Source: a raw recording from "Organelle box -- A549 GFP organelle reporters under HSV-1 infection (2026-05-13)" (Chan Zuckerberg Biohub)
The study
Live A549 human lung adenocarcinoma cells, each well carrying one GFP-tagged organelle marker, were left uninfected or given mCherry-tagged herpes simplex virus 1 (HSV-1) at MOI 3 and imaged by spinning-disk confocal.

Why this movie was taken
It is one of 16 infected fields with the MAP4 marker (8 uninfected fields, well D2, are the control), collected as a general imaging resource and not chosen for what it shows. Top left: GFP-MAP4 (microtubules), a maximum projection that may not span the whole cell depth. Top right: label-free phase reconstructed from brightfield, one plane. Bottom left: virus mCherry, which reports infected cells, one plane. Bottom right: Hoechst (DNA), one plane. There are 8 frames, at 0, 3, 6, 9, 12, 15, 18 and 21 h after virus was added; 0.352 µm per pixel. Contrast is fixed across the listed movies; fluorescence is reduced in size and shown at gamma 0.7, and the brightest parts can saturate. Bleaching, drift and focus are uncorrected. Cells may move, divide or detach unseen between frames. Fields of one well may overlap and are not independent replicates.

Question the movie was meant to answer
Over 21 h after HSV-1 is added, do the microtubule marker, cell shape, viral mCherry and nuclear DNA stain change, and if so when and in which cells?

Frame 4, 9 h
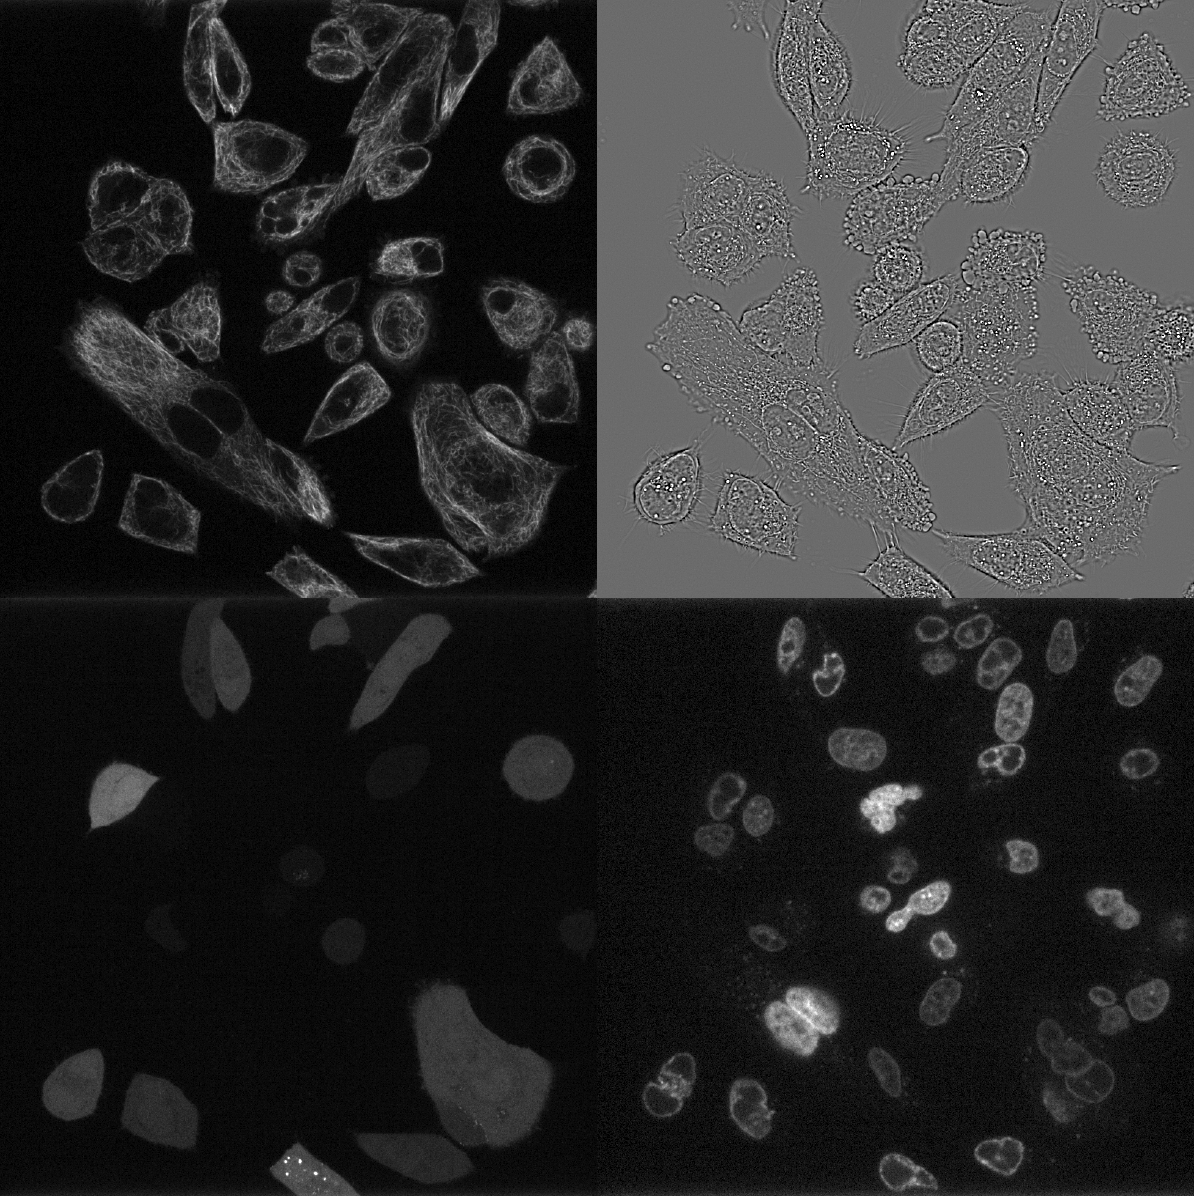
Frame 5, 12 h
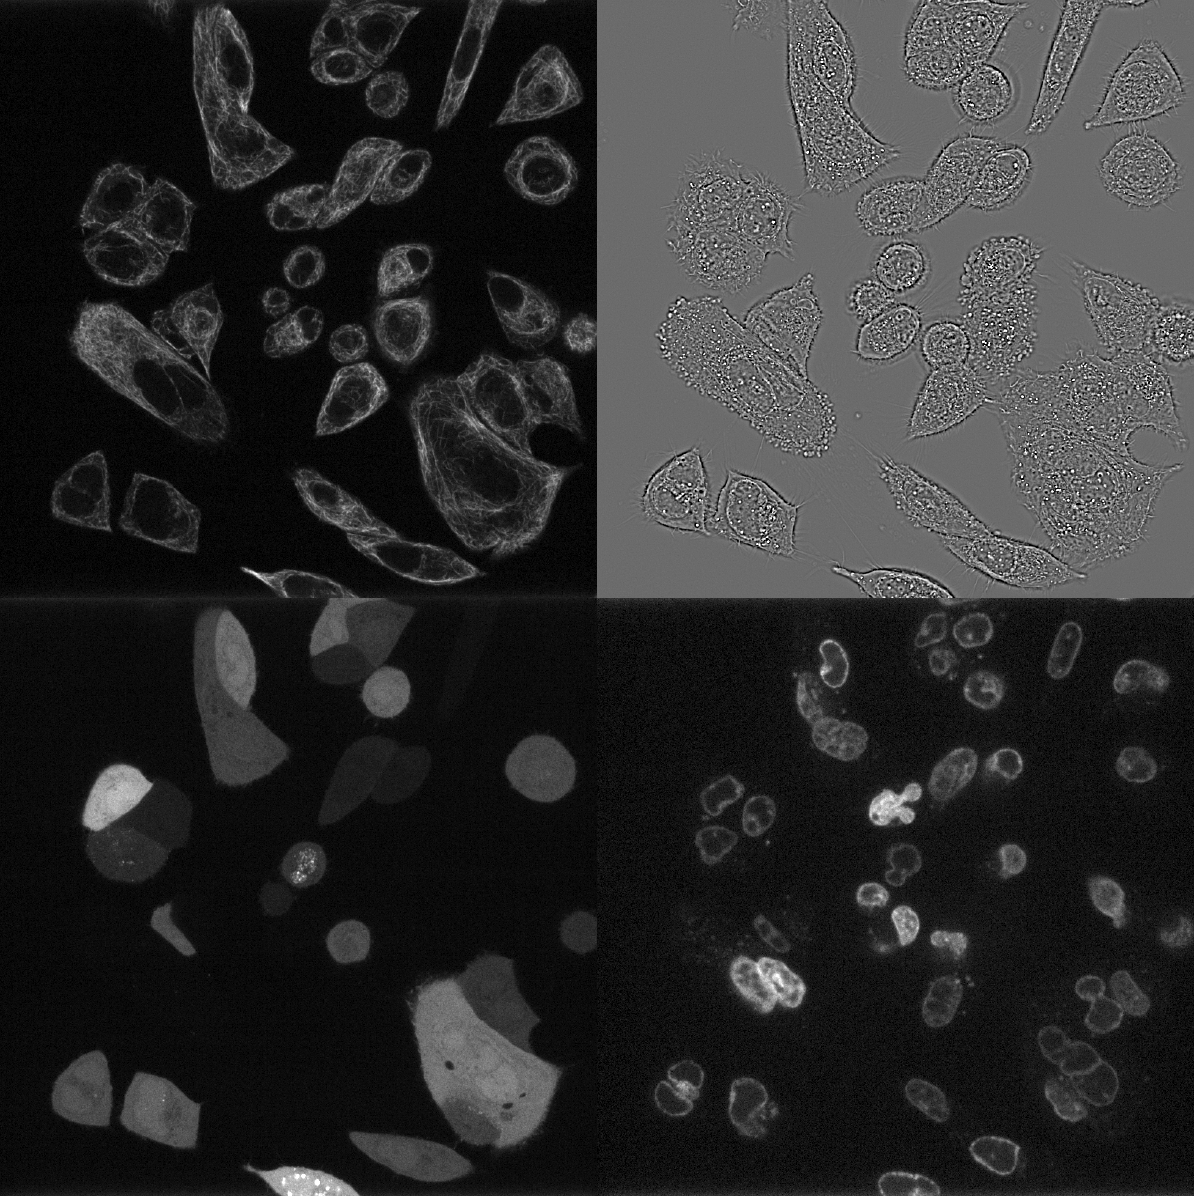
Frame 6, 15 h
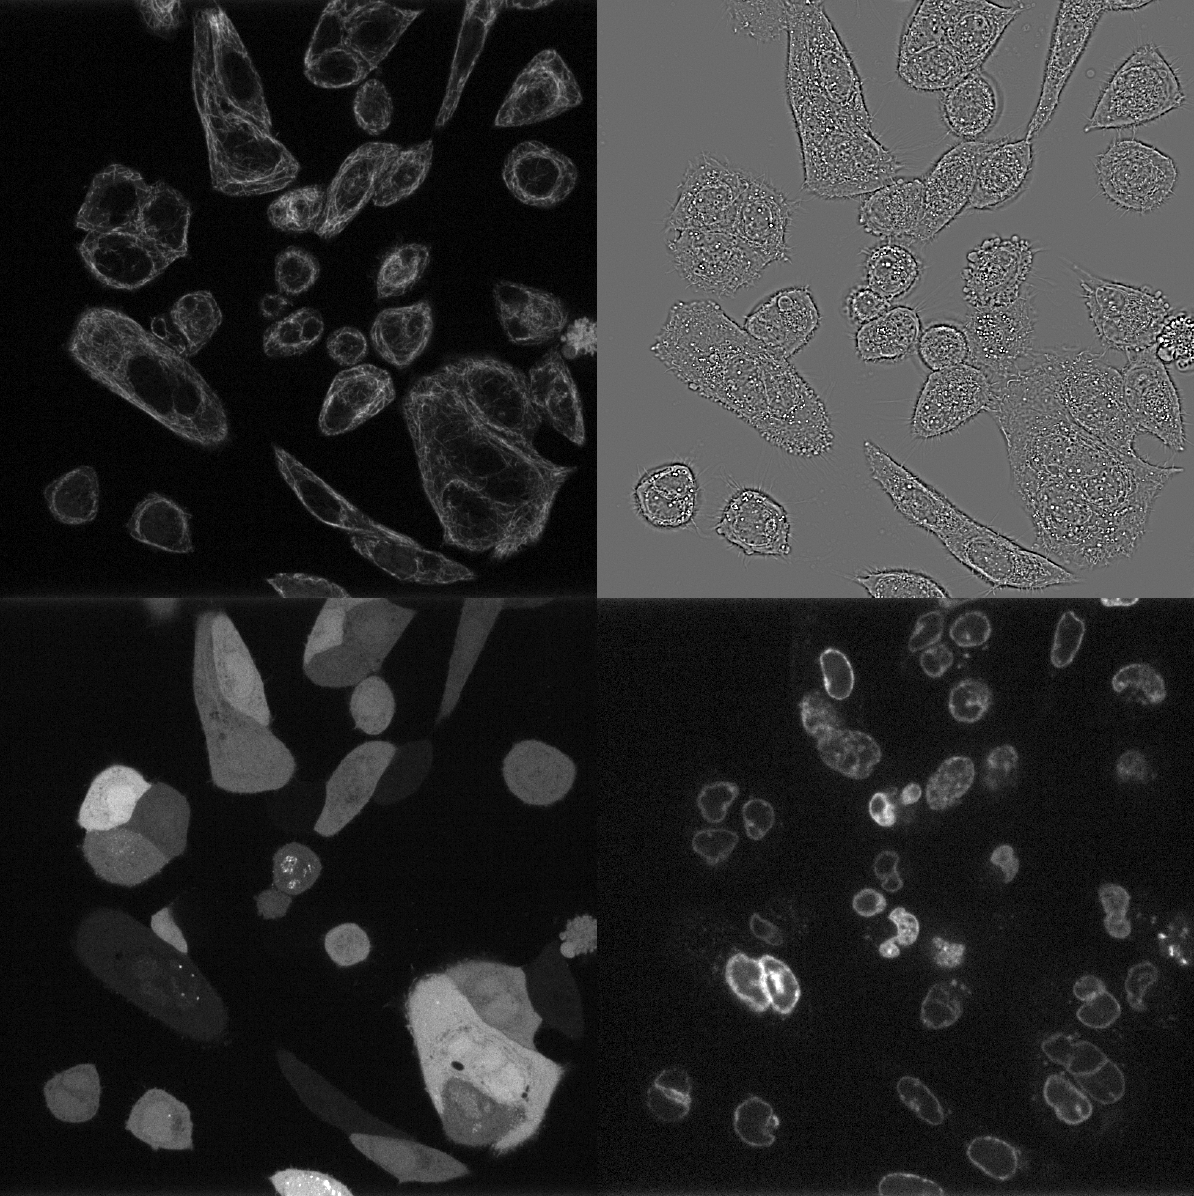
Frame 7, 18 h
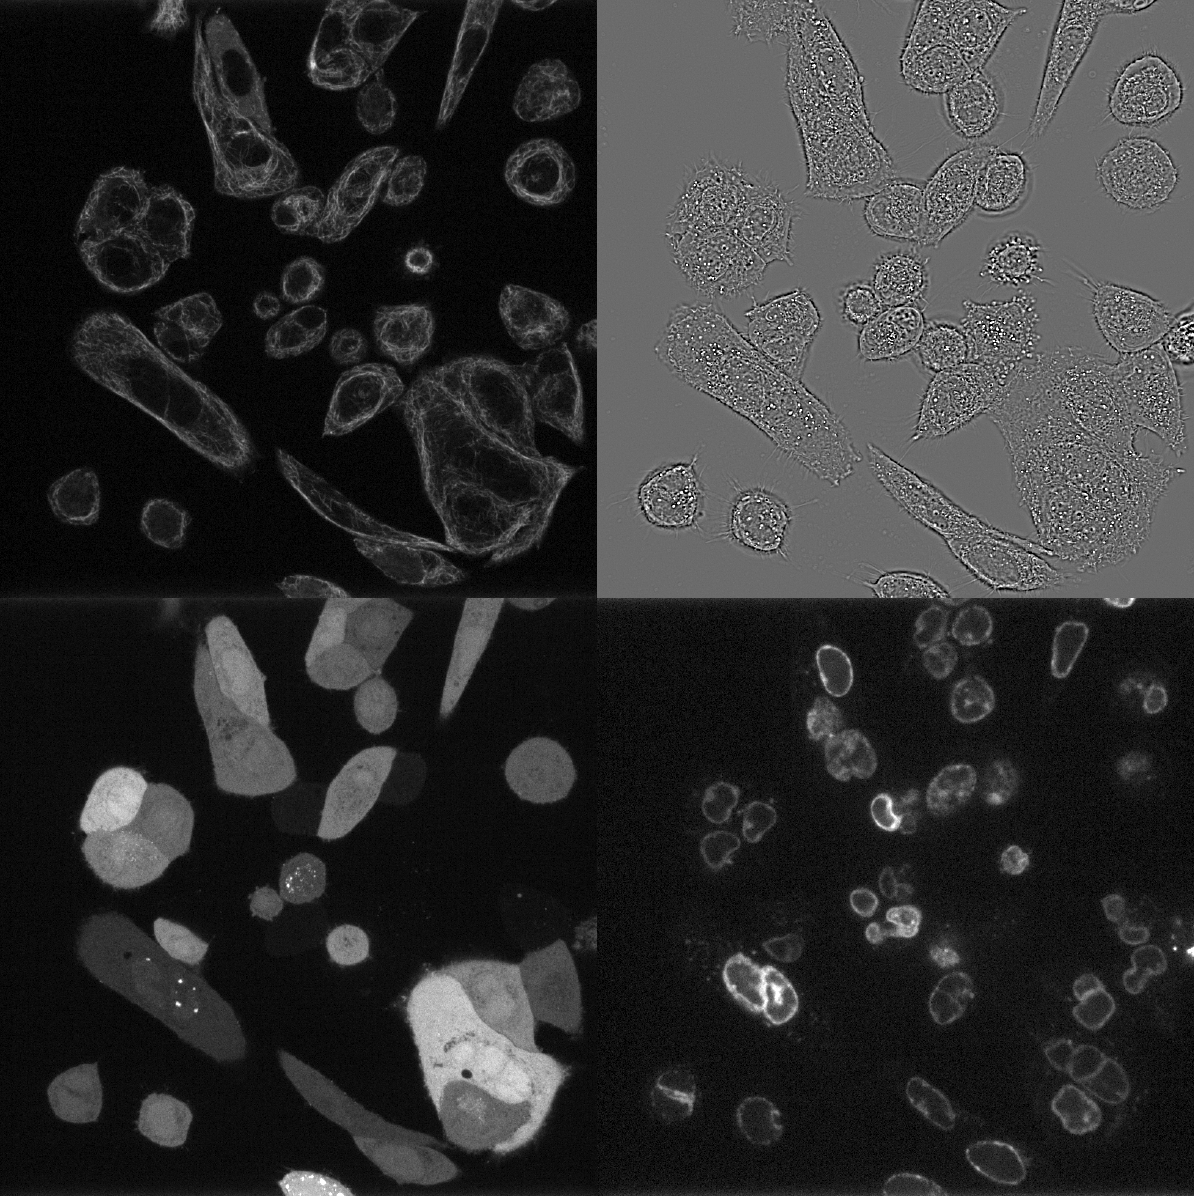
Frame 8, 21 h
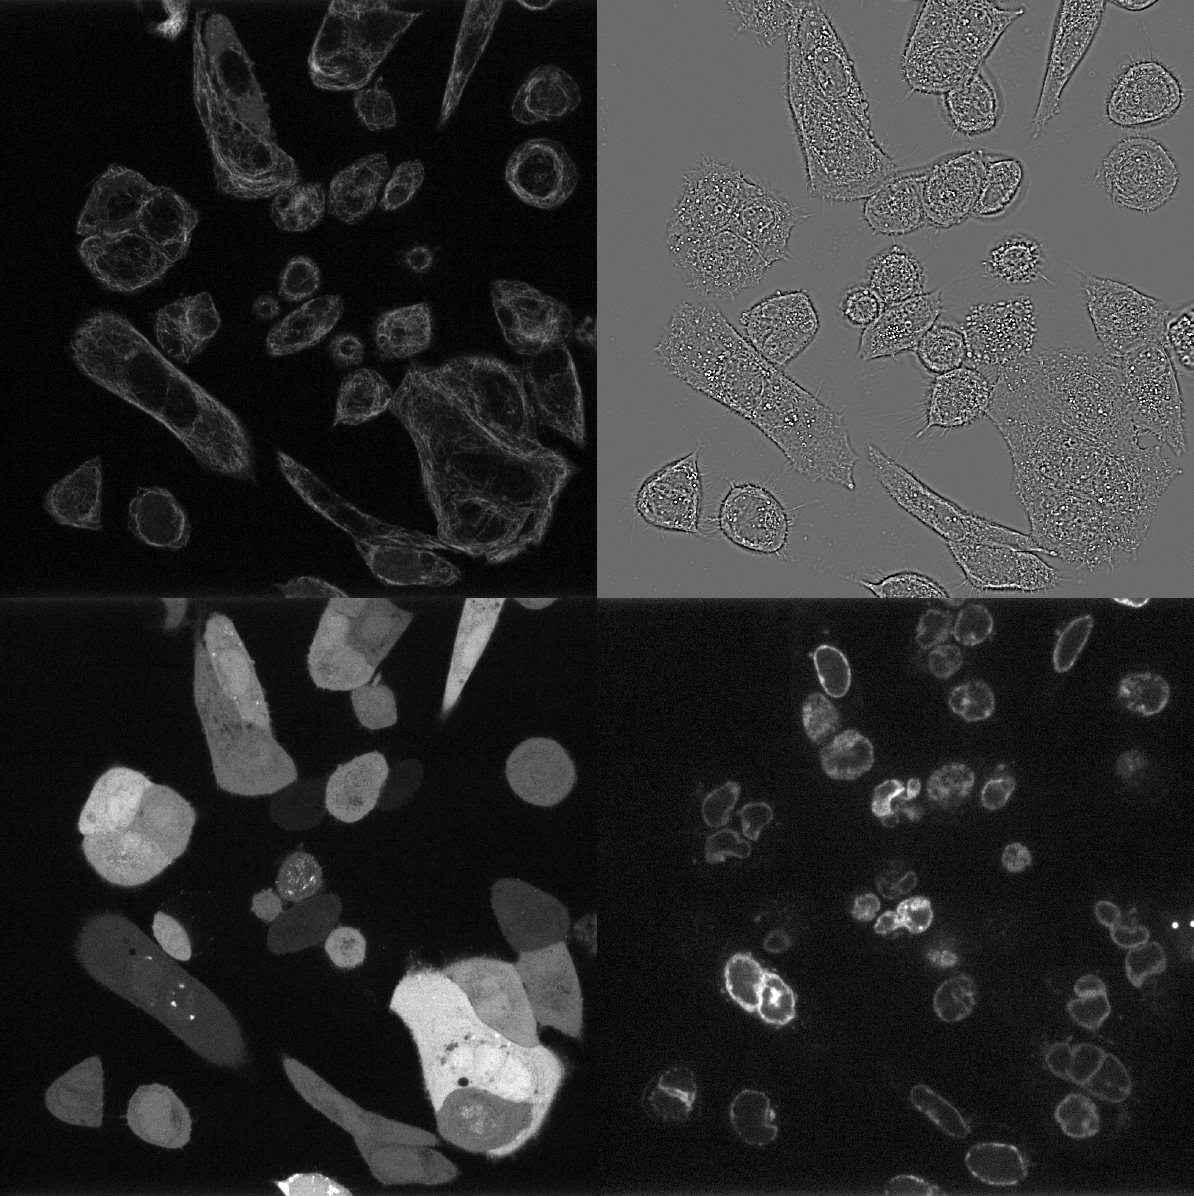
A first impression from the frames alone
MAP4 filaments give way to an even cytoplasmic haze in one infected cell while its touching neighbour keeps its network. Frames: this cell has dense MAP4 filaments up to 15 h, then at 18 and 21 h an almost even signal that still spares the nucleus. Its dimmer neighbour keeps filaments, and so does the large lower-right cell, which is brighter in mCherry, so bleed-through and total viral protein are poor explanations. Known: HSV-1 ICP0 can dismantle microtubules in other cells (PMC2882321). Inference: the cell crossed a switch-like step, either release of MAP4 from intact microtubules or loss of the microtubules. Most infected cells do not cross it by 21 h.

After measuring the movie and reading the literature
Few herpes-infected cells lose their MAP4 filaments
Three of 86 measured herpes-infected nuclei at 21 h, in three of four fields of one well, sat in cells whose MAP4 pattern had changed within one or two 3-hour frames from filaments to an even cytoplasmic haze; whether the microtubules were lost or only let go of MAP4 was not tested.

The decisive test is missing: tubulin was not imaged, so this record cannot tell lost microtubules from MAP4 that let go of them, nor show that a viral protein is responsible.

What is seen is a change of the GFP-MAP4 pattern. In the upper-left pair, one infected cell is filamentous up to 15 h and even at 18 and 21 h: GFP variation falls from 0.70 to 0.14 and 0.16, while the touching cell stays at 0.52-0.58. Hazy uninfected mitotic cells give 0.13-0.18. Mean GFP falls about 22%, the neighbour's does not, so redistribution is the main but perhaps not the only change (inference).

One clear cell in C2_0 (by 12 h) and one in C2_8 (by 15 h, with a few filaments left at first) do the same. A per-nucleus count gives 3 of 86 mCherry-positive nuclei at 21 h, all from one well; the main cell then lies just under the automatic cut (0.29 against 0.30), and a dim C2_9 cell is partly hazy. Two uninfected fields gave no interphase case in 298 nucleus-frames; the flagged cells were mitotic.

Artefacts: bleed-through is excluded by the GFP-dark, mCherry-bright nucleus and the low GFP floor in brighter cells. Filaments beside the cell stay sharp. The maximum projection may cover only a slab, since nuclei stay dark, so filaments at another depth are unlikely but not excluded. Three-hour sampling makes 'switch-like' an upper limit on duration.

The first reader held that viral protein level is a poor explanation. That is half right. High mCherry is not sufficient: 37 of 42 nuclei at 30 or more have under 10% hazy cytoplasm. But all three haze cells are in that brighter group, and 2 of 8 of the brightest are hazy, so a contribution is possible. Marginated DNA preceded the change in all three; other marginated cells keep filaments, by eye only. The main neighbour lacks margination and is probably a fusion product, hence an imperfect control.

Favoured: late loss of the array, releasing MAP4 (about 60%). Main rival: release of MAP4 from surviving microtubules (25%). Cell death may contribute (10%).

No paper accompanies the record. The nearest opened, PMC2882321, shows ICP0-dependent tubulin dispersal in Vero cells; PMC7948757 shows staged remodelling in live fibroblasts. New here is only the same-cell MAP4 time course in A549 and its rarity in this well. Imaging tubulin with MAP4 would settle it.

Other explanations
1. MAP4 released from surviving microtubules, for example by phosphorylation. For: uninfected mitotic cells show such a haze with GFP kept on the spindle. Against: no direct evidence here, and searches found no HSV report. Untested. About 25%.
2. Dying or leaky cell with secondary collapse. For: edge blebs and mCherry spots at 18-21 h; late blebbing is published; some GFP loss. Against: mCherry is retained, cells stay spread, and the C2_0 cell stays hazy for 9 h. About 10%.
3. Filaments outside the projected slab. The dark nucleus in a maximum projection suggests that the slab does not include cytoplasm above and below it, so this cannot be excluded without z-stacks. Against: touching cells stay sharp and three cells show it. About 4%.
4. mCherry bleed-through: rejected. Under 1%.
5. Mitosis: rejected, rim-stained nucleus and no spindle. Under 1%.

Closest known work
Nearest, PMC2882321 (opened, passages): HSV-1 ICP0 dismantles microtubules in Vero cells. Same: loss of the network in infected cells. Differs: fixed alpha-tubulin, globular remnants with ICP0, within 4 h of cycloheximide release. 
PMC7948757 (opened, passages): staged live HFF cells with SiR-tubulin, MOI 3; microtubules leave the MTOC, bundle near the nucleus, MTOC lost at stage 4, with blebbing. Same: late remodelling. Differs: no whole-cell haze in the passages read.
What is left as new: GFP-MAP4 followed in the same A549 cell through a late, rare change to haze.
PMC10374626 (opened, tubulin passage only): HSV-1 cell-to-cell variability; tubulin used for segmentation there.
PMC4352893, PMC6743305 (abstracts): MAP4 phosphorylation and microtubules, no virus. PMC5378911 (abstract): chromatin marginalization in HSV-1 infection.

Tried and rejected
Went against the reading: all three haze cells are in the brighter half for mCherry at 21 h (3 of 42 nuclei at 30 or more; 0 clear, 1 partial, of 44 below), and 2 of 8 nuclei at 50 or more. So a link to viral load is possible; with three cells it cannot be tested. What holds is that load is not enough: 37 of those 42 have under 10% hazy cytoplasm, and the C2_0 cell was dimmer than two touching filamentous neighbours at 12 h.
Failed test: a Hoechst rim index scored no nucleus as rimmed, even those plainly rimmed by eye, so cells with a rim and intact filaments were not counted; that point rests on pictures.
A first low-texture map was not selective and its area fractions were not used.
Kept separate: faint GFP over the nuclear area with filaments at the rim, common in C2_8, also in C2_9 and C2_6. A left-edge C2_0 cell lost contrast but kept filaments; not counted.
Cannot be run: tubulin state, z-depth, diffusion, events between frames.

